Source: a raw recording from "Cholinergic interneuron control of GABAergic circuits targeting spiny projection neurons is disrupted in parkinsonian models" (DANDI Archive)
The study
The authors ask how striatal cholinergic interneurons, which release acetylcholine, control GABAergic circuits acting on spiny projection neurons, comparing healthy mice with mouse models of Parkinson's disease.

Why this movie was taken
It is one of many repeated trials, collected to compare electrically evoked acetylcholine release between control and model mice; it was not chosen for what it shows. It comes from a Parkinson's disease model mouse (male C57BL/6; keywords list dopamine depletion), mouse 2, slice 2, field 3, trial 1. A 280 µm sagittal slice of striatum was imaged by two-photon microscopy (920 nm). GRAB-ACh3.0 is a membrane sensor that brightens when it binds extracellular acetylcholine. Left: fluorescence, fixed contrast. Right: dF/F against the 3 s before the pulse, from -20% (black) to +150% (white). A single electrical pulse is logged at 4.95 s, from a bipolar electrode outside the field. The clip runs 0 to 10.17 s, 199 frames, about 0.05 s apart. The field is a disc 50 µm across; black corners and central dot are unscanned. Fine flicker is photon noise. Smoothing over three frames blurs timing by about a frame; motion and bleaching are uncorrected. The record does not make clear whether any drug was present in this trial.

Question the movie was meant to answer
Does the sensor signal change around the pulse, and if so when, where, how much and for how long?

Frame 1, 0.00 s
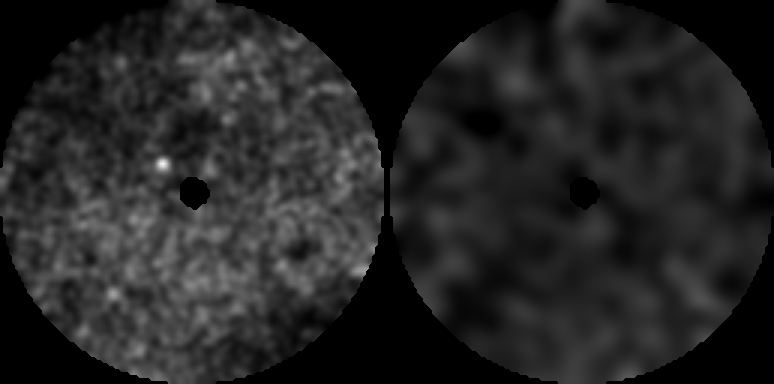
The striatal neuropil here is at rest, about five seconds before the pulse. GRAB-ACh3.0 sits in cell membranes, and its finely grained signal through most of the field fits a dense felt of thin axons and dendrites. The small dim gaps are probably structures with little sensor membrane, such as parts of cell bodies, vessels or fibre bundles. One compact bright spot may be sensor-rich membrane or autofluorescence.

From other work, cholinergic interneurons are only a few percent of striatal neurons, but their branching axons fill the tissue and many fire spontaneously even in slices. Acetylcholinesterase clears what they release quickly, and muscarinic autoreceptors restrain further release. Dopamine normally also inhibits these cells through D2 receptors, so dopamine loss could alter release. Acetylcholine in turn drives nicotinic receptors on GABAergic interneurons that inhibit spiny projection neurons. The pulse will test how much acetylcholine local axons can release at once, and how fast it is cleared.

For now dF/F stays near zero, with only weak patches that photon noise could produce, so no release event is evident. Because dF/F is relative to this trial's own baseline, steady acetylcholine tone could be present but unseen.

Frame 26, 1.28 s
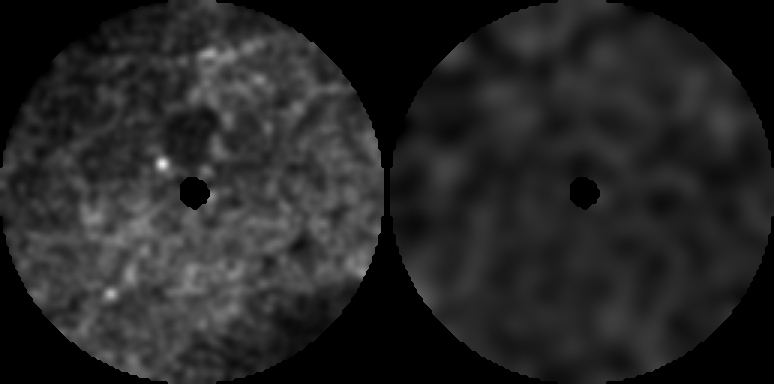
The striatal neuropil stays at rest through the first 1.3 s, with no spontaneous acetylcholine transient above the noise. The weak dF/F patches change place from frame to frame instead of growing, spreading or decaying at one site, as a release event would. Cholinergic axons may still be active: if they fire out of step, each small release could be cleared by acetylcholinesterase before it adds up to a visible signal.

dF/F is measured against the 3 s just before the pulse, and the tissue starts slightly above that reference, averaging about +4 to +5% in the first second and +3% by 1.0 to 1.5 s. Control and model slices in the same study start slightly high in the same way, so this slow decline is probably sensor bleaching rather than a falling acetylcholine tone.

The tissue's structure holds steady. The rounded dim gap beside the bright spot, about 6 to 7 µm across, persists, so it is real anatomy, probably part of a cell body or a small vessel. A thin, brighter line in the neuropil beyond it recurs in several frames and may be a sensor-bearing process.

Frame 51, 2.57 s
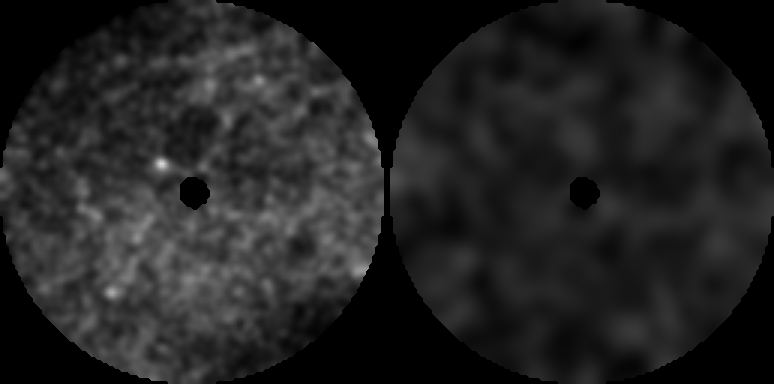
The neuropil still shows no acetylcholine transient: between 1.28 and 2.57 s no patch of GRAB-ACh3.0 signal rises and then decays at one place, and the faint dF/F mottling reshuffles from sample to sample as photon noise would. From about 1.95 s the tissue is inside the 3 s reference window, so an average near zero is now built into the measure. The lack of any brief, field-wide rise is still informative.

In other slice work, cholinergic interneurons often fire at roughly one to a few spikes per second, so active axons here would probably have fired several times by now. Their release may be too sparse or too poorly synchronised to stand out before acetylcholinesterase removes it, but silent axons would look the same. The dim gap and the larger sensor-poor region at the field's edge stay in place, so the tissue is stable enough for a later rise to be compared with this baseline.

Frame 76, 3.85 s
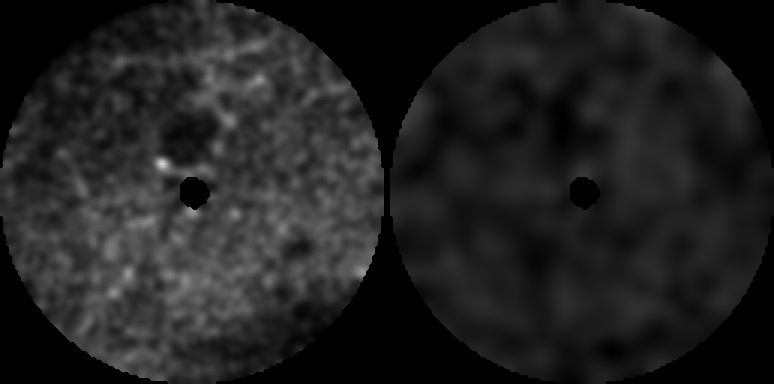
The striatal neuropil remains at rest, with no acetylcholine transient from 2.57 to 3.85 s, about a second before the pulse. A faint elongated dF/F streak near the field's edge at 3.18 s is gone by 3.44 s and is no stronger than the surrounding mottling, so it cannot be counted as release from a single axon. The darker dF/F patches around the rounded gap also shift between samples. They probably reflect photon noise, which weighs more where there is little sensor membrane, rather than local drops in acetylcholine.

The thin line beyond the gap runs roughly 20 µm in the same place, which supports the reading of a sensor-bearing axon or dendrite. Its contrast against its surroundings is steady on average, so the moments when it looks clearer are photon noise and not acetylcholine binding. Any ongoing release therefore remains too small, scattered or constant to resolve here.

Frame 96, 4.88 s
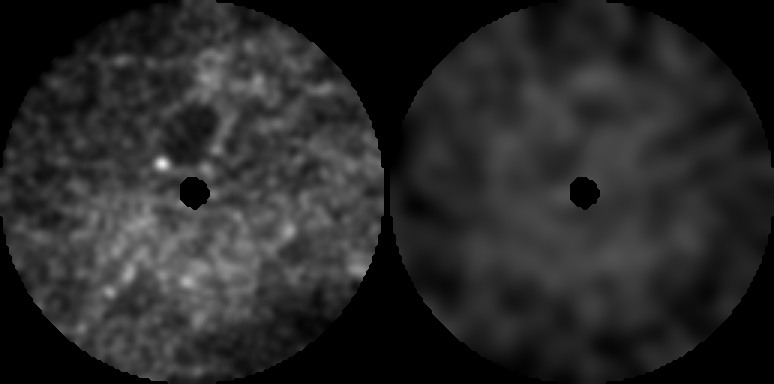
The cholinergic axons' response to the pulse makes its first appearance, although acetylcholine itself has probably not yet risen at this moment. After staying flat through 4.83 s, GRAB-ACh3.0 dF/F rises at 4.88 s to roughly 20% across the central neuropil. Unlike the earlier mottling, this is a joined-up lift tens of micrometres wide, as expected if many axons release at once and the transmitter spreads among them.

The rise appears just before the logged pulse at 4.95 s because each frame is averaged with its neighbours, so a quarter of the following frame is mixed into this one. Control and model slices in the same study show the same small central lift at the same moment, which smoothing explains and a chance spontaneous event or anticipation does not.

The rim remains at baseline, and this too recurs in the other slices whatever their anatomy. The disc is therefore probably scanned from rim to centre, so that only the centre of the frame containing the pulse was read after it. The gap and bright spot stay in place.

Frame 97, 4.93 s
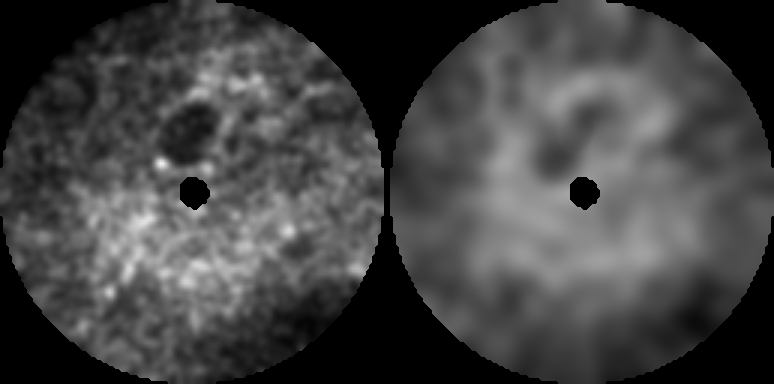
Acetylcholine is now rising steeply, as cholinergic axons across the field release it together. In one frame, GRAB-ACh3.0 dF/F climbs from about 20% to roughly 65-85% in the central neuropil. This is the frame during which the pulse arrives, which strengthens the reading of 4.88 s as the smoothed start of the evoked response. The pulse probably triggers axonal spikes directly, and release from many varicosities briefly outpaces acetylcholinesterase. No single source stands out, so the release sites are probably too dense to separate.

The rim is rising too, but reaches only about 25-40%. The same centre-first pattern appears in other fields, control and model alike, so it comes from a scan that reaches the centre later in each frame and not from release spreading outward.

The bright spot and part of the neighbouring gap barely respond while the surrounding neuropil brightens. This favours autofluorescence or unresponsive sensor for the spot, and sparse responsive membrane in the gap.

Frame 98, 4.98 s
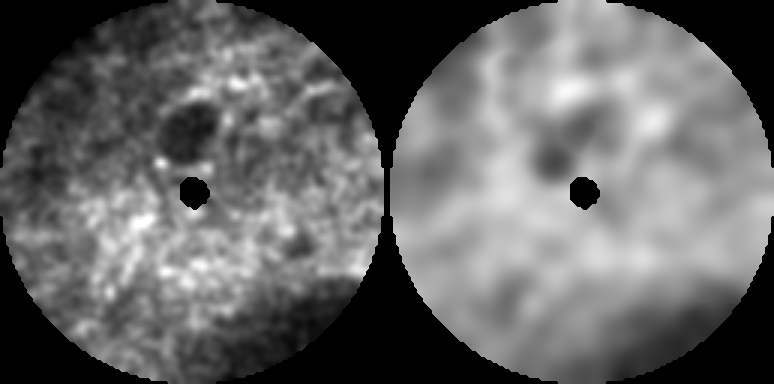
Acetylcholine now fills nearly the whole neuropil, as expected if one pulse recruits cholinergic axons throughout the field. GRAB-ACh3.0 dF/F reaches roughly 100-115% in the central neuropil, and most of the rim jumps from about 30-40% to 80-95%. The centre gained less than in the previous frame, so its rise is slowing while the rim catches up. This supports scan order over outward spread. Three-frame smoothing stretches a sudden rise, so release may have been nearly synchronous, with sensor binding helping set the visible speed.

Two patches a few micrometres wide beside the gap reach about 135-145%, growing where signal was already relatively strong at 4.93 s. They could be denser release sites or more responsive sensor, but adjacent smoothed frames share data, so noise remains possible.

The large sensor-poor region at the edge stays far lower, about 10-30%, and the gap also lags. Both probably contain little sensor membrane, so weak signal there does not show that acetylcholine is absent.

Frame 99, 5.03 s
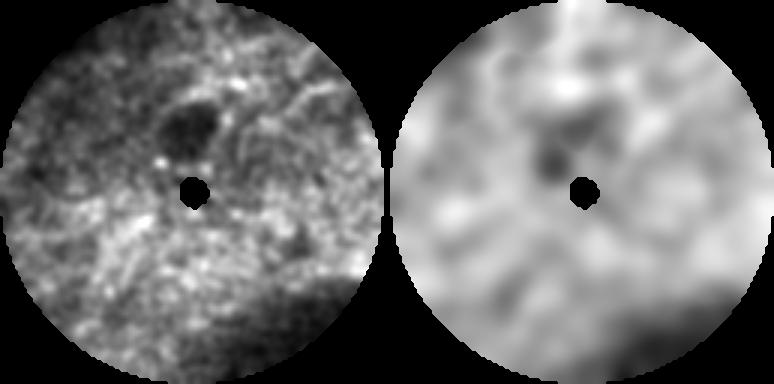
The evoked acetylcholine signal is at its peak for the field as a whole. GRAB-ACh3.0 dF/F in the central neuropil holds at roughly 90-110%, while much of the rim climbs from about 80-95% to 100-125%. The rim's catch-up, with no advancing front, fits near-synchronous release sampled in scan order.

The central plateau suggests that the initial release burst is largely over. Three-frame smoothing can broaden a sharp peak into a plateau, so continued release is not needed to explain it. Acetylcholinesterase and diffusion are probably already removing free transmitter, while sensor that has bound it stays bright for a while. The sensor itself takes about 0.1 s to switch on in slices (PMC9363114), so its own binding may set much of the rise seen here.

The two strong patches beside the gap persist, one near the top of the display range, and stretches of rim reach about 130-140%. Shared smoothed frames still prevent calling them release hotspots. The bright spot, gap and large sensor-poor region remain weak, so the response still follows the sensor-rich neuropil.

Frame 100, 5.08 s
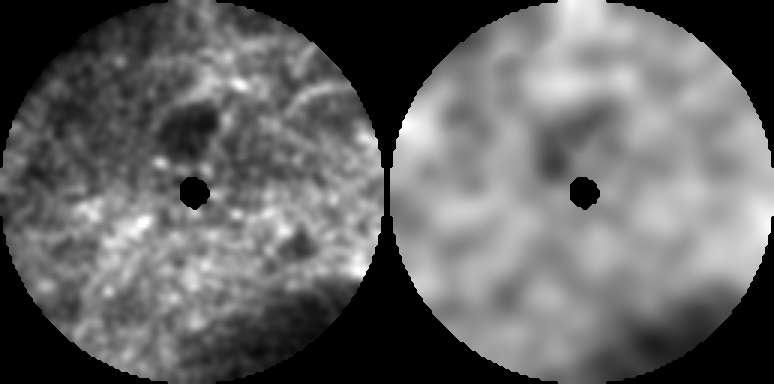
The acetylcholine signal has passed its peak in the central neuropil and is starting to fall. GRAB-ACh3.0 dF/F there slips from roughly 90-110% to 75-95%. The drop is modest but shared across tens of micrometres, so it is unlikely to be local noise. Acetylcholinesterase is probably clearing transmitter faster than axons add it, and bound sensor is beginning to let go. The visible decline therefore probably lags the fall in free acetylcholine.

Much of the rim is also slightly lower, though parts of it still hold about 110-130%. A centre that turns down while parts of the rim stay high fits the scan-order reading, with the centre sampled later in each frame.

The strong patch beside the gap fades to about 125-130%, while the one across the field drops to near its surroundings. That weakens the case for the latter as a release hotspot. The gap, bright spot and large sensor-poor region still respond weakly.

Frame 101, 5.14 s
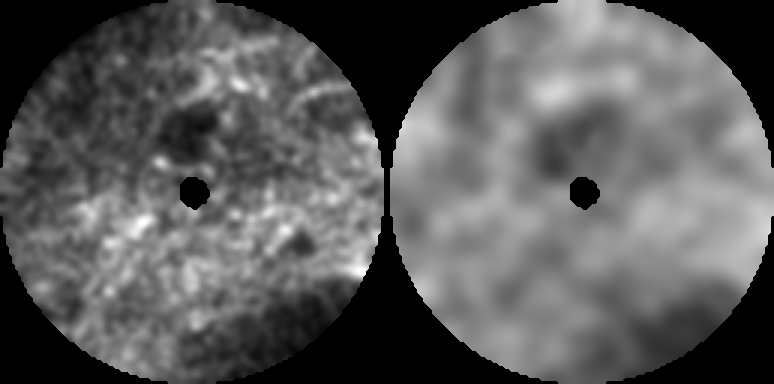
Clearance now dominates across the whole field. Over this one frame GRAB-ACh3.0 dF/F in the central neuropil falls from roughly 75-95% to about 60-85%, and the rim now falls clearly too. Its brightest stretch, next to the large sensor-poor region, drops from about 135-145% to 105-120%. Because centre and rim decline together with no retreating front, acetylcholine is probably being hydrolysed locally throughout the tissue, with some diffusing away, rather than draining from one side.

The fall begins within about 0.1 s of the peak, which fits a brief release burst. It also argues against strongly blocked acetylcholinesterase, though sensor unbinding shapes this decay and the drug state is unknown.

The strong patch beside the gap still holds about 115-125%. Its persistence over several frames, beyond the reach of smoothing, favours a real local difference in release or sensor response. The neuropil on the gap's other side is dimmer, about 50-65%, but sensor brightness is lower there, so noise may contribute.

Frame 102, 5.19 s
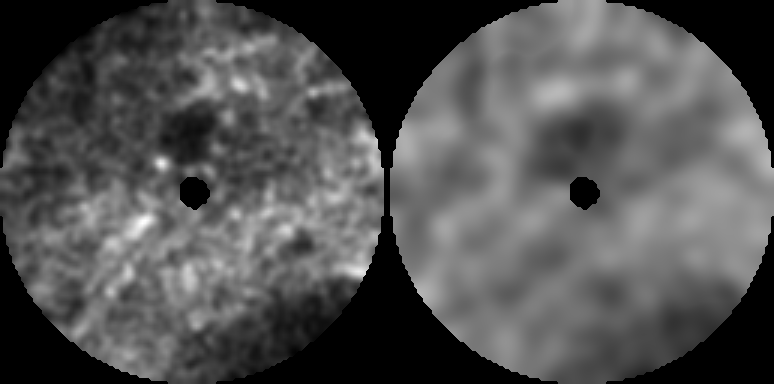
Acetylcholine clearance continues to set the signal across the field. Over this frame GRAB-ACh3.0 dF/F in the central neuropil drops from about 60-85% to roughly 45-70%, and most of the rim settles near 65-85%. The step is again modest and shared, with no retreating front, which fits acetylcholinesterase acting throughout the tissue while bound sensor gradually lets go. No second rise interrupts the fall, so there is no sign of a further synchronous burst, though weaker ongoing release could be hidden under the decay.

The strong patch beside the gap falls to about 100% but stays above its surroundings. Because it declines along with them, a larger initial response there is more likely than prolonged release. The gap falls to about 10-25%, while its neighbouring bright spot stays bright as the neuropil dims, further favouring autofluorescence or unresponsive sensor.

A thin diagonal process stands out more clearly in the neuropil, without a matching dF/F peak, so it marks structure rather than a release site.

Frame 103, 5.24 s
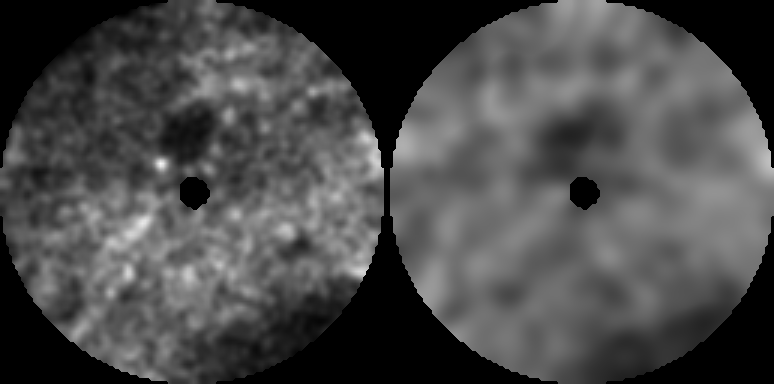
Acetylcholine clearance continues, and the sensor signal in the central neuropil is now about half its peak, some 0.2 s after the plateau. GRAB-ACh3.0 dF/F there slips from roughly 45-70% to 40-60%, a smaller step than those just after the peak. The decline is slowing in absolute terms, as expected when each moment removes a similar fraction of what remains. Hydrolysis by acetylcholinesterase, diffusion and unbinding from the sensor can all shape this decay, so it cannot give the lifetime of free transmitter.

The strong patch beside the gap drops from about 100% to 70%, yet still stands about a third above the rest of the neuropil, which averages about 50%. It declines with its surroundings, which fits a locally larger response rather than release that lasts longer.

The gap is back near baseline, at about 10%. Few photons come from there, so this early return does not show faster clearance. A small stretch of rim holds at about 80-100% while the rest falls, and without a wider rise it does not establish new release.

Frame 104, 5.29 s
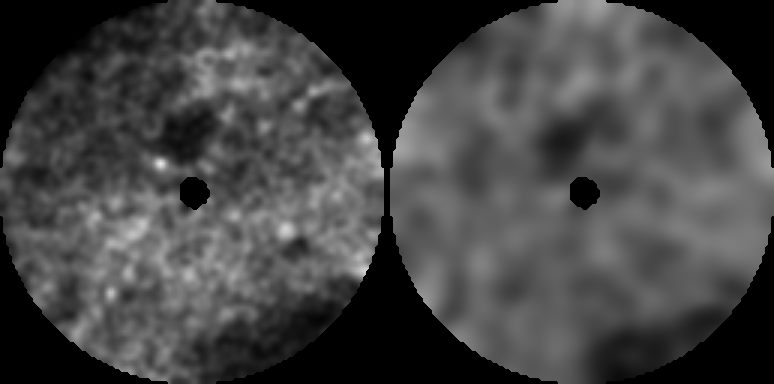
Acetylcholine's imprint on the sensor keeps fading, now more slowly: GRAB-ACh3.0 dF/F in the central neuropil eases from roughly 40-60% to 35-55%. The smaller step fits a decay that removes a similar fraction each moment. Free transmitter may have fallen further than this, since the sensor can stay bright after acetylcholine is hydrolysed, but a low level of continuing release could also hold up the tail.

The rim stretch that lagged in the previous frame drops to about 65-80%, so it does not show renewed release. The strong patch beside the gap is weaker but still among the brightest neuropil, at up to about 75% against a field average near 45%. It keeps roughly the same proportion above its surroundings, so the local response was larger rather than longer. A darker patch of about 20-30% appears in the dimmer neuropil beside the gap, where few photons make noise a likelier cause than faster local clearance.

Much of the large sensor-poor region is back near baseline, while the sensor-rich neuropil stays clearly raised, so recovery is still incomplete about 0.35 s after the pulse.

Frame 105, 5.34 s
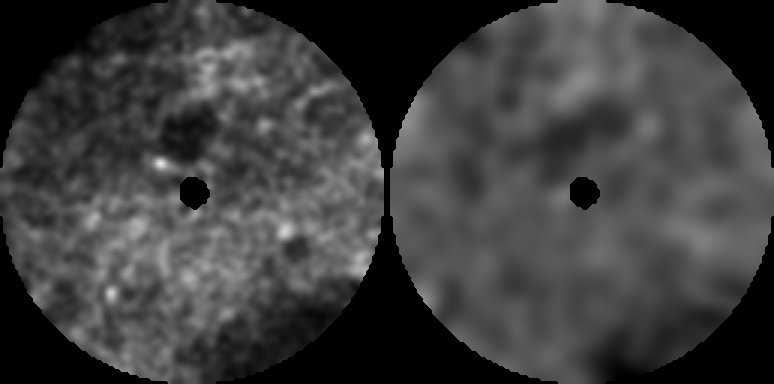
The acetylcholine sensor continues to recover throughout the neuropil, with GRAB-ACh3.0 dF/F in the centre easing from roughly 35-55% to 30-45%. The loss is small but shared across tens of micrometres, which fits local hydrolysis and gradual sensor unbinding better than transmitter draining toward one edge. The strong patch beside the gap still reaches about 70%, and short stretches of rim about 60-70%. Neuropil that responded strongly at the peak still tends to be brighter now, so the unevenness is a lasting difference in response size and not fresh noise in each frame. More release sites or more responsive sensor could produce it.

This tail need not mean that nicotinic receptors on GABAergic interneurons still see much acetylcholine. Free transmitter may already be low while some sensor stays bound, although weak continuing release would look similar.

The darker patch in the dim neuropil persists at about 10-20%, but these smoothed frames share data and that area yields few photons, so faster local clearance is still not shown. The gap stays near baseline, and near-black spots in the sensor-poor region are probably noise, not acetylcholine falling below its resting level.

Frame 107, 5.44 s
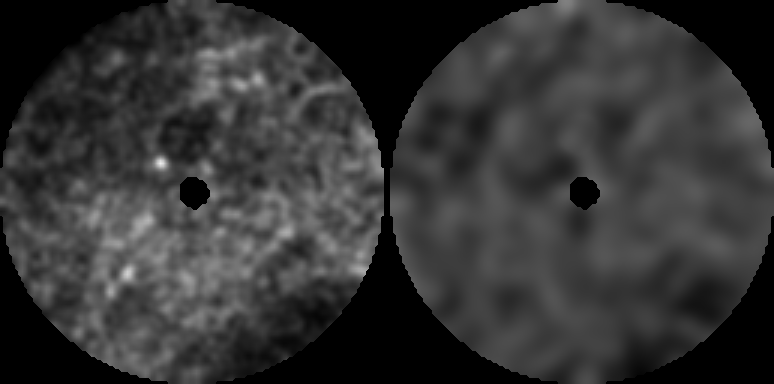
Acetylcholine's imprint on GRAB-ACh3.0 keeps fading, with dF/F in the central neuropil falling from about 30-45% to 20-30% in a tenth of a second. The signal took roughly 0.2 s after its plateau to halve, and has about halved again in the next 0.2 s. Such a nearly constant fractional loss is what one rate-limiting step would give, whether that is sensor unbinding or removal of acetylcholine. A control slice in the same study loses its signal faster, so unless conditions differed, unbinding alone is unlikely to set the pace here. The steady rate weakens, without excluding, the suggestion that continuing release holds up the tail.

The short raised stretches of rim are mostly fading toward the centre's level, so centre and rim are finishing together, with no site of prolonged release.

Small patches near baseline, about 0-10%, appear in the dim neuropil and shift between frames, so they are probably photon noise rather than faster clearance. The bright spot beside the gap remains bright while dF/F around it is low, again favouring autofluorescence or unresponsive sensor. Most sensor-rich neuropil is still above baseline about 0.5 s after the pulse.

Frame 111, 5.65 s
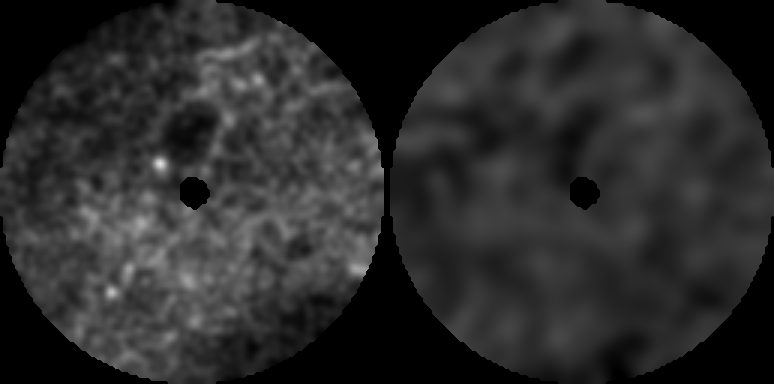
Acetylcholine's imprint on the neuropil is nearly gone: GRAB-ACh3.0 dF/F in the central tissue eases from about 20-30% to roughly 8-18% over 0.2 s, in small shared steps. The signal has now roughly halved for a third time in about 0.2 s, so one nearly constant rate, with a time constant near 0.3 s, describes most of the fall. That leaves little need for continuing release, but it does not say whether acetylcholine removal or sensor unbinding sets the rate. Blocking acetylcholinesterase prolongs this sensor's evoked signal in healthy striatal slices (PMC13449880), so enzyme activity can matter on this time scale. No second rise appears, so the axons show no rebound burst yet.

A dark dF/F crescent of about -10 to 0% forms within the gap from 5.55 to 5.65 s, but so few photons come from there that equally dark spots appear at rest. It does not show acetylcholine falling below its resting level. The tissue did shift sideways by about 0.2 µm at the pulse and is only slowly returning. This is far too little to create the field-wide response, though it could tint fine edges, so patches near zero around the gap cannot show that clearance finishes there first.

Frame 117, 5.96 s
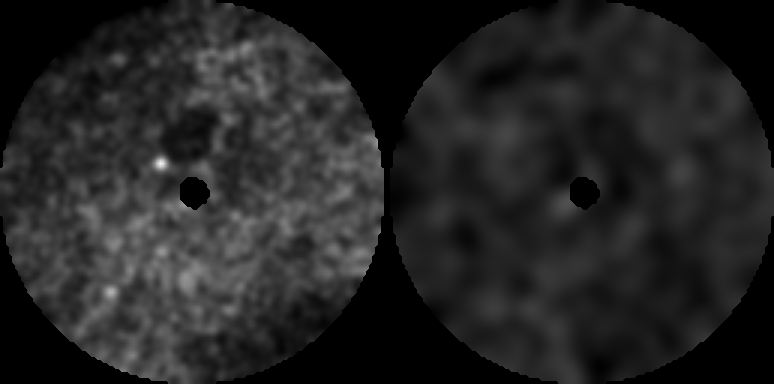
The neuropil has nearly returned to its pre-pulse state. GRAB-ACh3.0 dF/F in the central tissue eases from about 8-18% to roughly 0-8% between 5.65 and 5.96 s, with most of the loss by about 5.80 s. About 1 s after the pulse, most bound sensor has probably released its acetylcholine, and acetylcholinesterase is keeping the free transmitter low. A residual of a few percent is hard to separate from noise and slow bleaching, so exact completion cannot be timed.

No second field-wide rise interrupts recovery, so this trial still shows no synchronous rebound. Nor does the tissue sink broadly below baseline, as a strong pause in tonic release might cause, but if resting tone occupies little sensor, such a pause would be invisible.

The dark crescent in the gap breaks up and dark patches appear elsewhere, as photon noise would. The sideways shift of the tissue since the pulse is still about 0.1 µm, so it is recovering more slowly than the acetylcholine signal and is not part of it. A small patch of about 15-25% near the unscanned centre at 5.96 s is too brief and local to call release.

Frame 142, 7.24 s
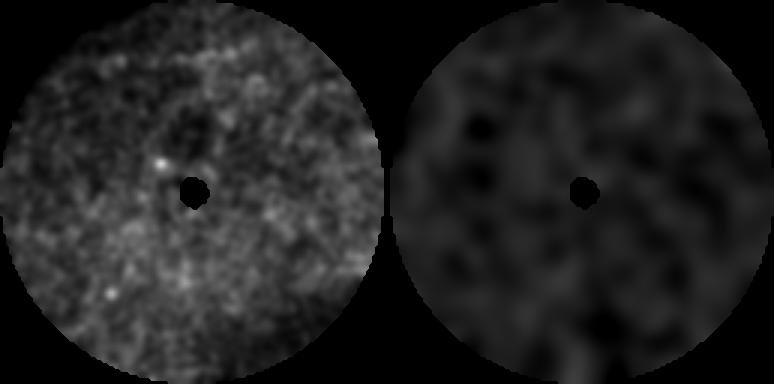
The striatal neuropil is back at rest. By 6.16 s, GRAB-ACh3.0 dF/F in the central tissue lies within a few percent of zero, and it stays there through 7.24 s, about 2.3 s after the pulse. Little bound sensor from the burst can remain, and this trial gives no sign that one pulse left acetylcholine tone lastingly raised. Cholinergic axons may have resumed scattered firing, with acetylcholinesterase again removing each small release before it shows.

No second field-wide rise appears, so there is still no synchronous rebound. A pause in cholinergic firing remains possible, since low resting tone would leave the sensor little room to dim.

Dark dF/F patches at 6.57 and 7.24 s change place and resemble the mottling before the pulse, so they are probably noise. The bright spot and the thin process beyond the gap flicker in the same independent way before and after the pulse, so their brightness at any one moment says nothing about acetylcholine.

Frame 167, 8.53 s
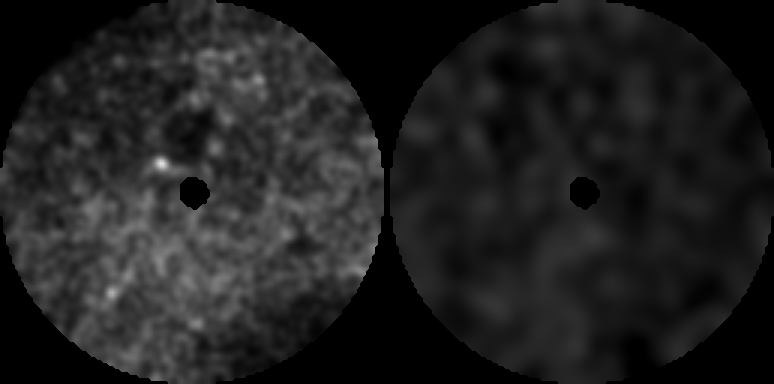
The striatal neuropil stays at rest from 7.24 to 8.53 s, now about 3.6 s after the pulse. GRAB-ACh3.0 dF/F remains within a few percent of zero, with no late field-wide release. Small patches, such as one near the gap at 8.12 s, are gone by the next sample, so they are probably noise rather than release from single axons. The evoked acetylcholine signal was therefore a single burst, with no sign that it set off a later synchronous wave through the cholinergic network.

A return to baseline shows that the sensor has recovered, not that the axons have. Vesicle depletion or muscarinic autoreceptor inhibition could still limit release, and only a second pulse would reveal it.

The field average now sits about 2% below its reference. It has been sinking by slightly less than 1% per second, the same pace as before the pulse, so slow bleaching explains it better than a pause in cholinergic firing or a lasting fall in acetylcholine.

